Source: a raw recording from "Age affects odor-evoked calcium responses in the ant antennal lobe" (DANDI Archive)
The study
The authors image the antennal lobe of living clonal raider ants (Ooceraea biroi) about two weeks old (nurse-like) or two months old (forager-like) during odour stimulation, to ask whether odour coding differs with age. Odours are five general odorants and two alarm pheromones, at 3% or 48%.

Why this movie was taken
It is one of many recordings, not chosen for what it shows. A 60-day-old worker (clonal line B) received 48% ethanol, a general odorant, triggered from 2.4 to 7.4 s. The same ant has another 48% ethanol recording in the set. GCaMP6s (two-photon) reports calcium in Orco-positive olfactory sensory axons in the glomeruli. Right antennal lobe; up is lateral, right is anterior. Top row: mean of 4 planes, 25-70 µm deep; bottom: mean of 4 planes, 85-130 µm. Left: fluorescence; right: dF/F against the first 3 volumes (dark grey no change, brighter a rise, black a fall). 40 volumes, 1.21 s apart, 0 to 47.18 s; 0.385 µm per pixel. Only 8 of 33 planes are used, so some glomeruli are missed. Aligned in x and y only: depth motion can cause flicker or mottling, and bleaching is uncorrected.

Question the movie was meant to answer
Does calcium in the antennal lobe change around the ethanol stimulus in this older ant, and if so where, when and for how long?

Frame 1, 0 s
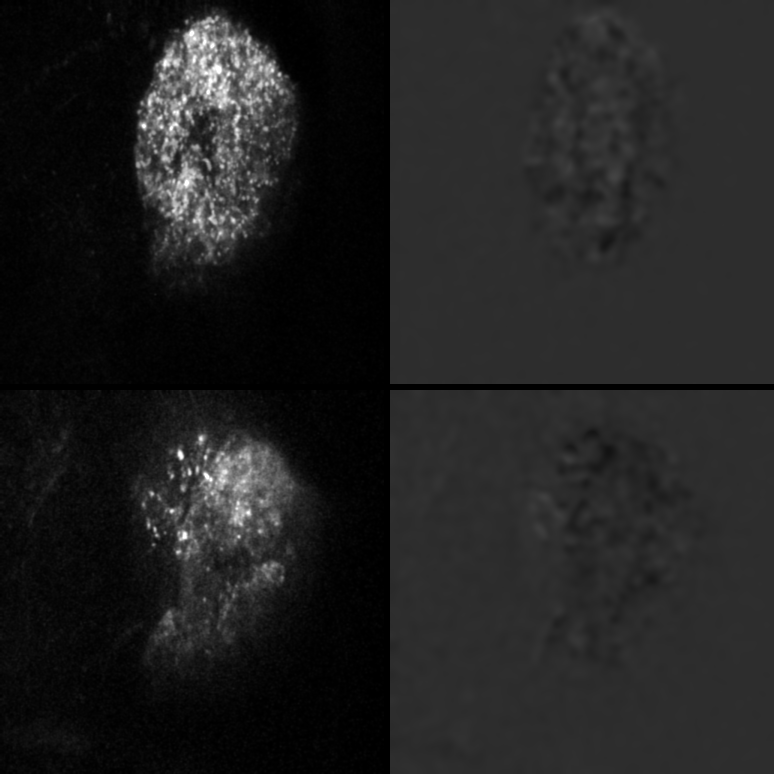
The olfactory sensory neurons of this 60-day-old ant are at pre-stimulus baseline, 2.4 s before the ethanol trigger. Their cell bodies lie in the antenna, and their axons end in glomeruli of the antennal lobe. From work in other insects, neurons sharing a receptor generally converge on one glomerulus. An odorant opens receptor-Orco channels, the neuron spikes, and calcium enters its terminals, where it drives transmitter release onto projection and local neurons. GCaMP6s here reports that presynaptic calcium, so an odour should appear as a rise in particular glomeruli, smoothed by the sensor's slow decay.

In the superficial slab, labelled axons pack the lobe densely as fine puncta around a dimmer core, probably a region with few labelled terminals. Deeper, labelling is patchier: intense puncta cluster posterolaterally, perhaps axon bundles or swollen terminals, beside a diffuse anterolateral neuropil and fainter medial glomeruli. Raw brightness mixes indicator amount, axon density and depth with resting calcium, so bright spots need not be active.

The dF/F maps show only weak, fine-grained patches above and below zero, with no glomerulus-shaped rise. This volume belongs to its own reference, so near-zero change is expected; the mottling probably reflects slight depth motion. The test is whether ethanol raises calcium, in which glomeruli, and for how long.

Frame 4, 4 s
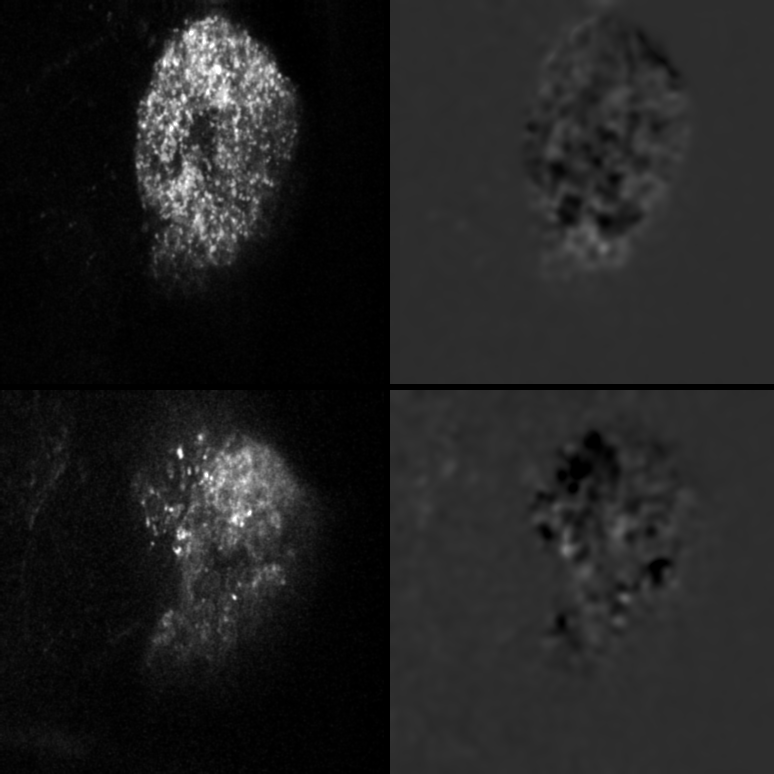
The antennal lobe probably shifts in depth about a second after the ethanol trigger, and this movement hides any clear sensory-axon response. GCaMP6s signal stays near baseline through 2.4 s, apart from faint mottling and a slight rise at the superficial medial margin, then changes sharply in the next volume. In the deep slab, several posterolateral puncta and the anteromedial neuropil dim while other puncta brighten among them, and a faint fibre-like structure posterior to the lobe also becomes clearer. Different tissue entering the slab explains these mixed changes better than terminals losing calcium. Odour-driven presynaptic inhibition could lower terminal calcium, but would not readily brighten structures outside the lobe.

The superficial medial margin now shows the most coherent rise, bordered by a fall. It could be a responding glomerulus or neuropil moving into view; persistence through the odour and decay afterward would favour calcium. The movement may be a muscular reaction to ethanol or airflow, or a coincidence.

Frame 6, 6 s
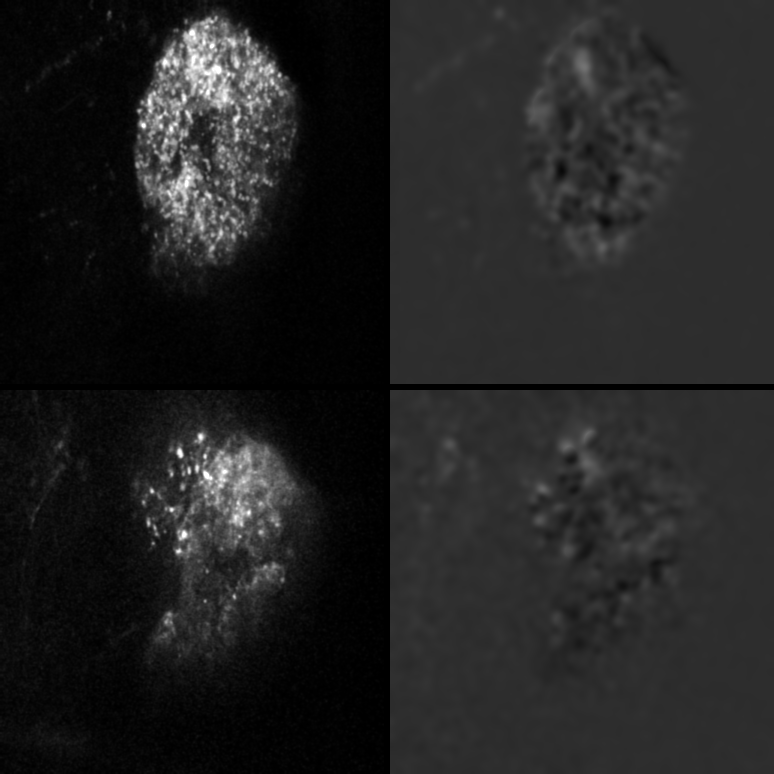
Sensory axons in an elongated lateral area of the superficial lobe probably respond to ethanol, while the lobe as a whole settles back toward its starting depth. This patch, roughly 13 by 7 µm and so plausibly one glomerulus, appears at about 5 s, between one and two volumes after the trigger. It is then about 16 to 18% above baseline while its surroundings stay within a few per cent. At 6 s its puncta keep their baseline arrangement and simply shine brighter, as they should if calcium enters terminals already in the slab. A fainter area at the posterior margin rises by 10 to 16% over the same two volumes, but an edge is more easily changed by movement.

Movement explains most of the rest. Deep posterolateral puncta that had dimmed recover by about 6 s, as does most of the anteromedial neuropil, and such fast, patchy recovery fits tissue returning to the slab better than terminals being released from inhibition. The superficial medial rise holds at about 5 s, then weakens as the deep tissue recovers, so it now looks more like displaced neuropil than a responding glomerulus. A thin fibre outside the lobe stays brighter, so some displacement or tilt probably remains.

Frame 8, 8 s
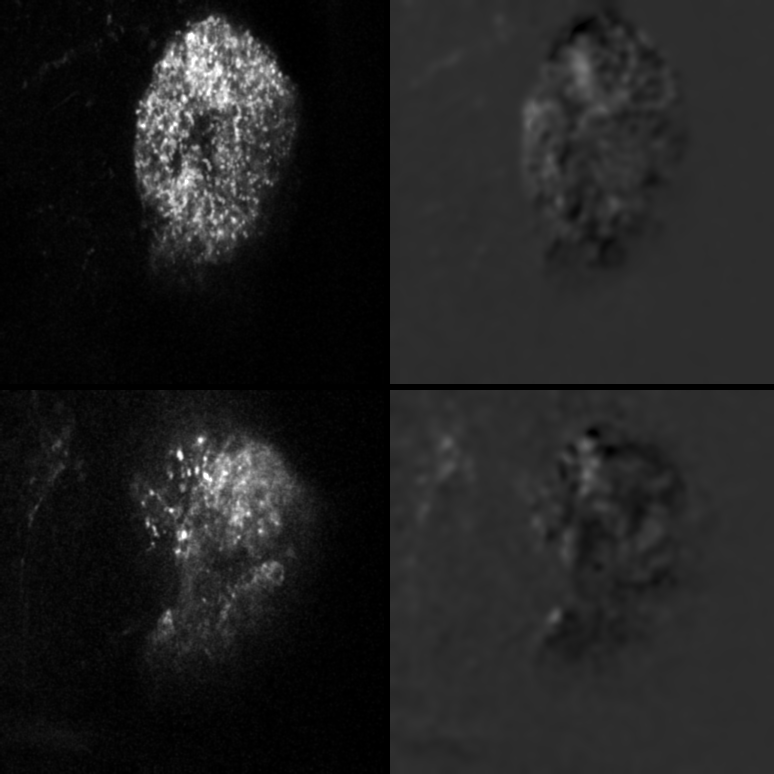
The lateral superficial axons stay active through the end of ethanol and just after it, and at about 7 s they can be judged almost free of movement. The superficial slab has then nearly regained its baseline pattern and the medial rise has nearly gone, yet the lateral patch remains about 15% above baseline with its puncta in their original arrangement. A displacement large enough to brighten it should have changed the tissue around it as well. Calcium in the terminals of a few ethanol-sensitive neurons is therefore the likelier cause. The posterior-margin patch also persists, at 16 to 20% above baseline, and broadens at 8 s; it is a weaker second candidate because it lies on the edge.

By 8 s the lobe appears to shift again, about a second after ethanol ends. The medial margin and the lateral tip fall below baseline, rims of the deep anterolateral neuropil darken together, and the structure posterior to the lobe brightens. Simultaneous edge losses and signal gain outside the lobe suggest movement or tilt rather than inhibition of terminals. A deep streak beside the posterolateral puncta peaks near 7 s and then breaks up; it could be a brief axonal response, though its timing between two movements leaves it uncertain. A small deep posteromedial spot also persists.

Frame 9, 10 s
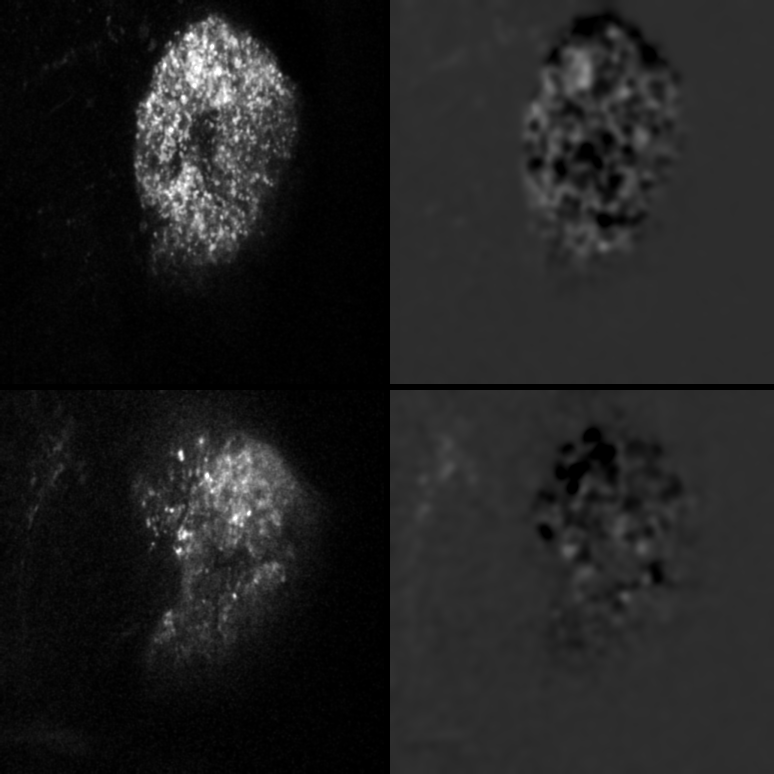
The antennal lobe has probably moved again, further than before and about 2 to 3 s after ethanol ended, while the lateral superficial axons still carry their raised signal. Terminals across both slabs now differ from the reference in a fine mosaic of rises and falls. The superficial puncta are rearranged around the dim core, and deep posterolateral puncta fade while spots appear within the neighbouring neuropil. Neurons sharing a glomerulus should change together, so this salt-and-pepper pattern fits tissue replacement better than odour-driven inhibition.

The superficial medial margin swings from below baseline to above it as the posterolateral puncta dim, the same pairing seen at 4 s. Its return without odour strengthens the view that the earlier medial rise was displacement, and suggests the ant's own movement may be involved.

The lateral patch is at its highest so far, about 26% above baseline, while its surroundings have fallen by about 8%. Part of this gain is probably displaced tissue, because the patch widens as the mosaic appears, but lingering terminal calcium probably supplies the rest. In Drosophila, 5 s odours evoke a delayed second calcium component in sensory-axon terminals, released from internal stores [PMC3226658], so a signal outlasting the odour is not unusual. The posterior patch breaks into mottling but remains raised. The deep streak and posteromedial spot are gone, which weakens those two as responses.

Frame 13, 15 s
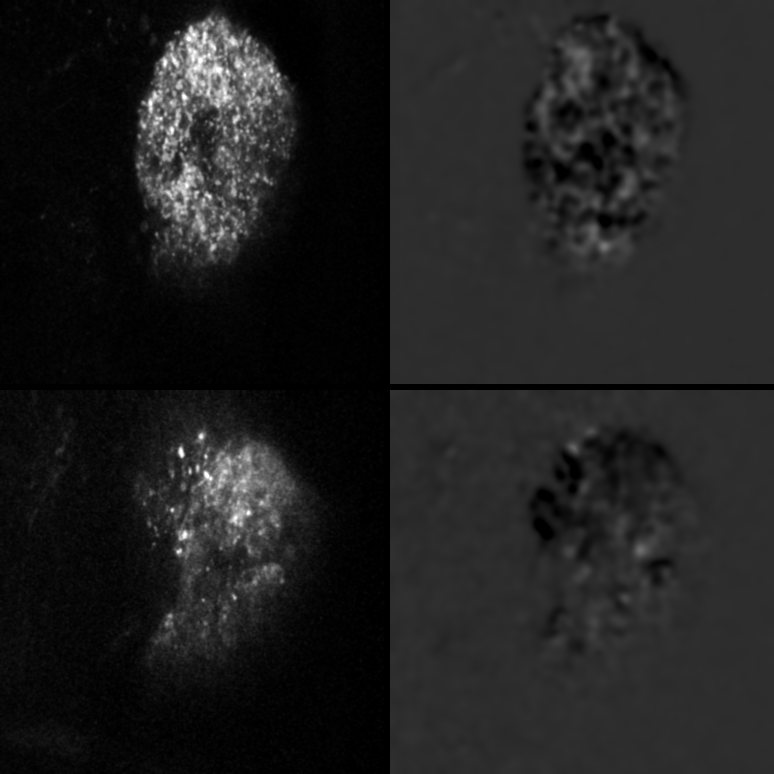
The lateral superficial axons lose signal gradually while the antennal lobe stays displaced for several seconds and then partly returns, 3 to 7 s after ethanol ended. The lateral patch falls from about 26% above baseline at 11 s to 22, 20 and 15% by 15 s. Over this time the mosaic around the superficial core keeps nearly the same pattern, so the tissue in view is much the same and position alone does not explain the decline. Slow clearance of terminal calcium, with GCaMP6s adding its own lag, is the likelier cause.

The deep posterolateral puncta remain far below baseline from 11 to 13 s. By 15 s the most lateral ones have recovered abruptly, some slightly above baseline, while those along the posterior edge, which fell step by step from 10 s, stay low. Such a sudden recovery, splitting one cluster, fits tissue sliding or tilting back into the slab better than terminals recovering from inhibition.

The medial margin dips at 13 s and is raised again at 15 s, so its pairing with the deep puncta is looser than I suggested at 10 s; tilt may move the slabs differently.

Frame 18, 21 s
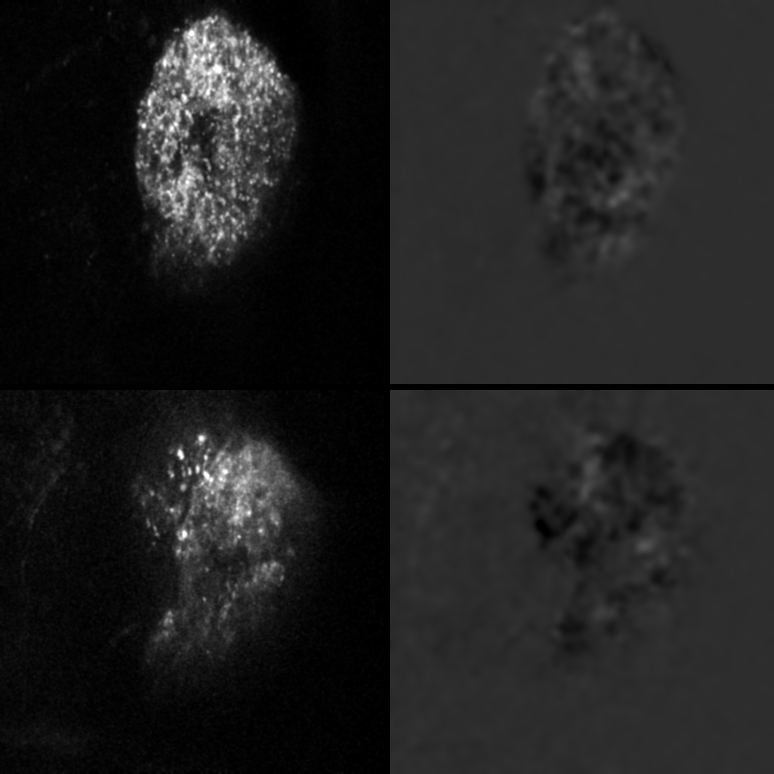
The antennal lobe slips back into its displaced position and then largely returns about 13 s after ethanol ended, while the calcium signal in the lateral superficial axons continues to fade. The lateral patch is about 18% above baseline at 16 to 17 s, 13% at 19 s and only 7% at 21 s. At 21 s the superficial slab lies almost as close to its baseline pattern as it did at 7 s, when the same patch was about 15% above baseline. Half the signal has therefore gone at a similar position, which supports decaying terminal calcium, although the mosaic still adds to the patch when the lobe is displaced.

Most other changes come from movement. The deep lateral puncta that had recovered at 15 s fall far below baseline again by 16 s and stay low through 19 s. By 21 s they recover abruptly while the superficial mosaic fades, though the posterior-edge puncta remain low. Terminals regaining calcium would not be expected to restore so many fine details in both slabs within one volume. A streak beside the posterolateral puncta also reappears, arguing against my earlier suggestion of a brief axonal response. The deep anteromedial rise keeps its neighbouring fall, as a shifted structure would. Slight dimming of the superficial core could be residual offset or bleaching.

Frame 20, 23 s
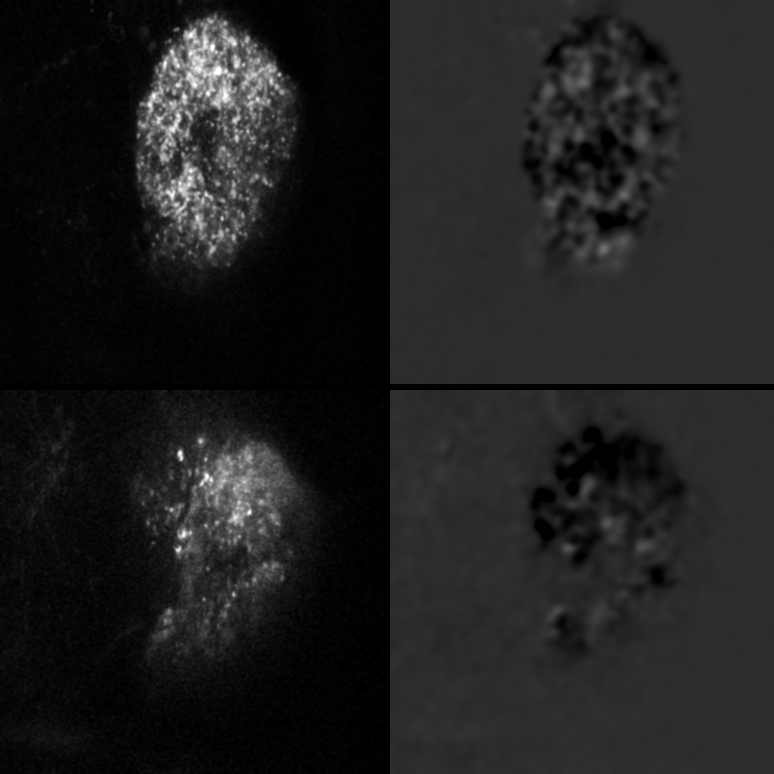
The antennal lobe is displaced again about 14 to 16 s after ethanol ended, so the return at 21 s was brief, and little of the lateral axons' calcium signal is left. By 22 s the deep lateral puncta, just recovered, fall far below baseline as the fine mosaic of rises and falls returns across the superficial slab and its lateral rim darkens. Losing so many terminals in both slabs within one volume, without odour, fits tissue leaving the slabs better than inhibition or calcium clearance.

A second step follows by 23 s: the deep anterolateral neuropil dims further, and the superficial medial margin rises beside a sharp fall. This resembles the pattern at 4 s, strengthening the case that the early rise was displaced neuropil. Its lag behind the puncta suggests that tilt accompanies the depth shift. The superficial lateral patch is 9 to 13% above baseline as the mosaic returns, about half its height when the lobe sat in a similar position at 10 to 12 s. This remainder is what displacement alone seems to add; the extra seen earlier was probably calcium that has since cleared. The ant's own movements probably drive these repeated shifts, though the muscles involved are not visible.

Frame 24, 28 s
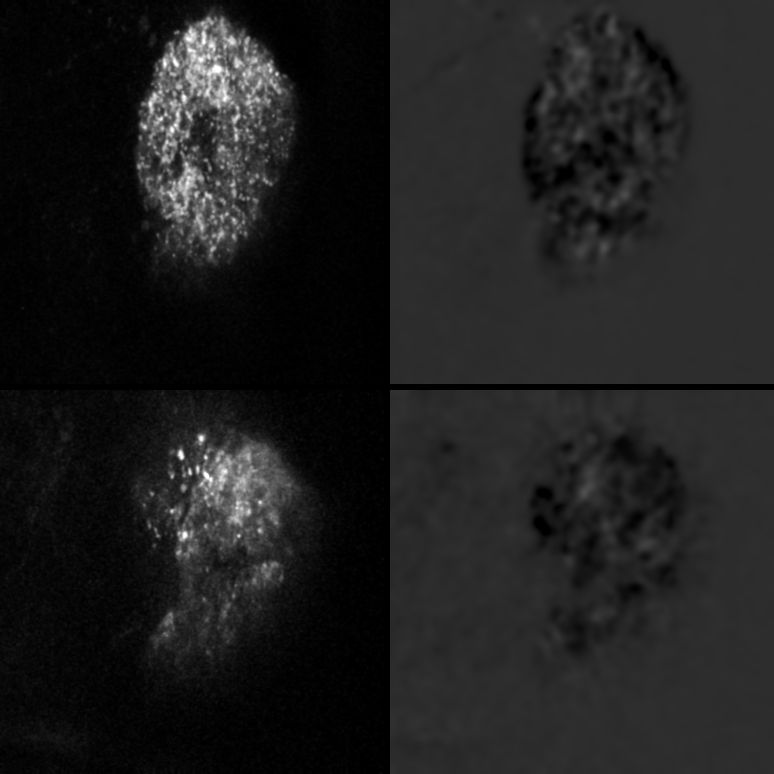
The antennal lobe holds its displaced position until about 27 s and then largely returns within one volume, about 21 s after ethanol ended, with no glomerulus-shaped rise in the sensory axons. The deep lateral puncta lighten only slightly at 24 s, darken again at 25 to 27 s, and by 28 s are back near baseline, while the posterior-edge cluster stays low, as it did at 21 s. The same terminals recovering in the same split pattern fits tissue moving between two preferred positions, perhaps a resting and a shifted posture, better than repeated calcium changes.

The superficial lateral patch and the mosaic weaken with this return, as position-dependent signals should. The superficial medial rise fades earlier, by 25 s, while the deep puncta remain low, so tilt probably varies separately from depth. After the return, much of both slabs lies slightly below baseline, with dark superficial anterior and posterior rims; residual offset and bleaching could both contribute, so this is not good evidence of inhibition.

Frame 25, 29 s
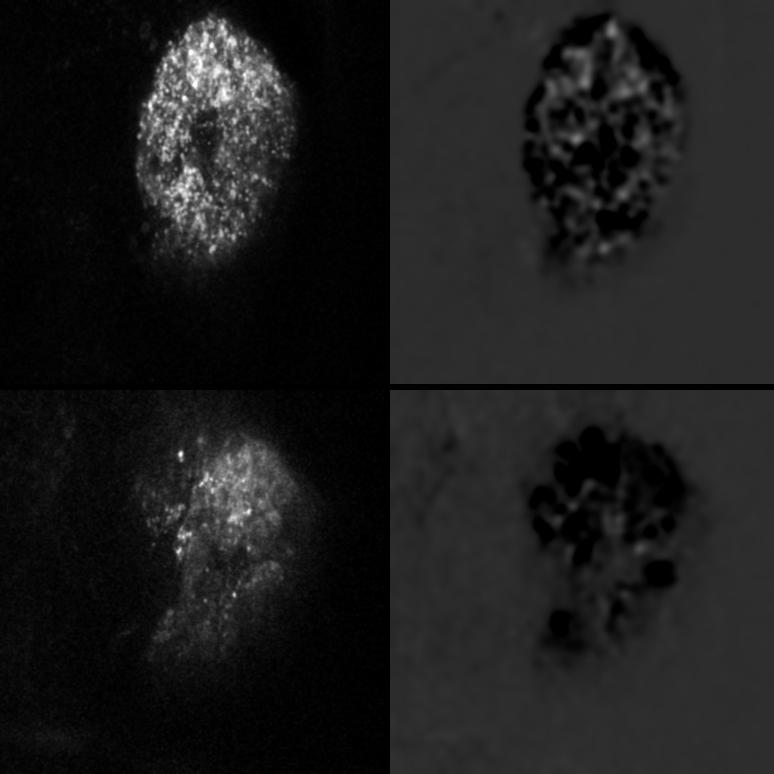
The antennal lobe leaves its near-baseline position again within one volume, about 22 s after ethanol ended, so the return at 28 s was brief and nothing suggests new activity in the sensory axons. Most deep lateral puncta vanish, while other fine puncta become clearer along the neuropil's posterior border and in the medial lobe. Axon terminals cannot rearrange this fast, so different tissue has probably entered the slab. The superficial mosaic returns at the same moment, with the lateral rim dark and the patch beneath it raised, as displacement alone now seems to do.

The deep loss also takes in the anterolateral rim and two compact areas, one anteromedial and one posteromedial. Their size could suggest inhibited glomeruli, but they darken together with the puncta and without odour, so displacement is likelier. Such widespread loss suggests a larger shift or different tilt, making my two-position idea at 28 s too simple.

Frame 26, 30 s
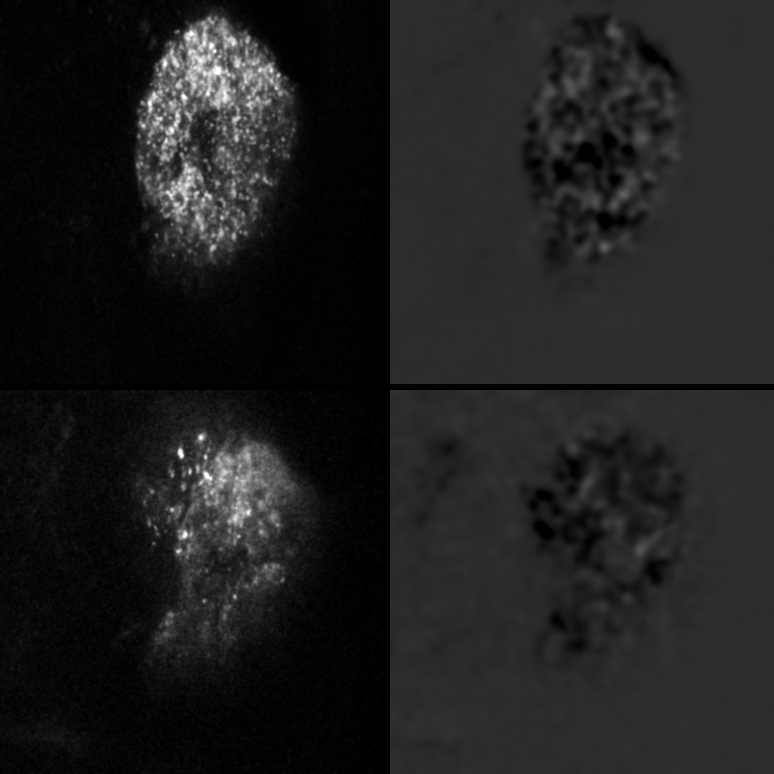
The antennal lobe swings back toward its starting position within one volume, about 23 s after ethanol ended, and the sensory axons show no new response. The deep lateral puncta that vanished at 29 s reappear in their earlier arrangement, and most of the anterolateral neuropil returns close to baseline. The posterior-edge puncta stay low, as after the returns at 21 and 28 s, so this near-rest position seems reproducible even if the excursions vary.

The two compact deep areas that looked like possible inhibited glomeruli shrink to small remnants in the same step, which supports displacement over inhibition. The anteromedial remnant again lies beside a narrow rise, as a shifted structure would.

The superficial mosaic and lateral patch weaken at the same time, but the core stays below baseline and a thin anterolateral rim is dark. The return is therefore probably incomplete, with bleaching perhaps adding to the core's loss.

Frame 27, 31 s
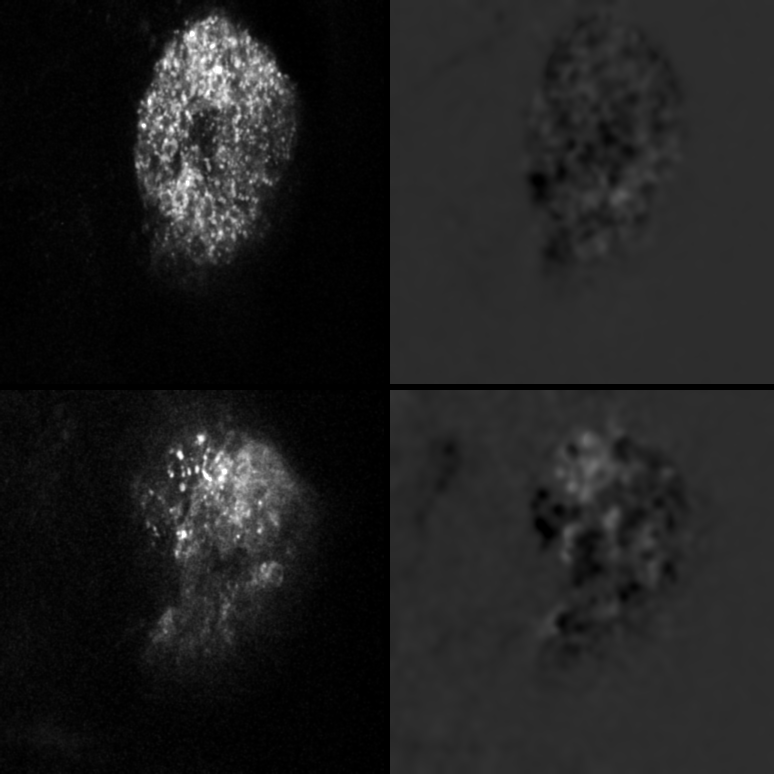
The antennal lobe settles closer to its starting position superficially while its deeper tissue shifts a new way, about 24 s after ethanol ended. The superficial mosaic fades nearly to baseline and the lateral patch with it, so the axons that rose with ethanol are back at their starting signal. The core lightens too, so at least half of its loss at 30 s was residual offset, not bleaching, which cannot reverse this way.

In the deep slab, the lateral puncta and the neuropil beside them rise above baseline as a coherent patch. Spontaneous calcium entry into a group of terminals could produce it, but a response to ethanol this late is unlikely. Extra puncta also appear among the familiar ones, and mixed rises and falls develop elsewhere in the deep lobe. Displacement beyond rest in the opposite direction is therefore likelier, perhaps with tilt or movement partway through the volume sparing the superficial slab. The structure posterior to the lobe is also below baseline, but it has been dimming since about 25 s, through both near-rest and displaced volumes, so it points to a slow drift or bleaching rather than to this reversal. The posterior-edge puncta remain low.

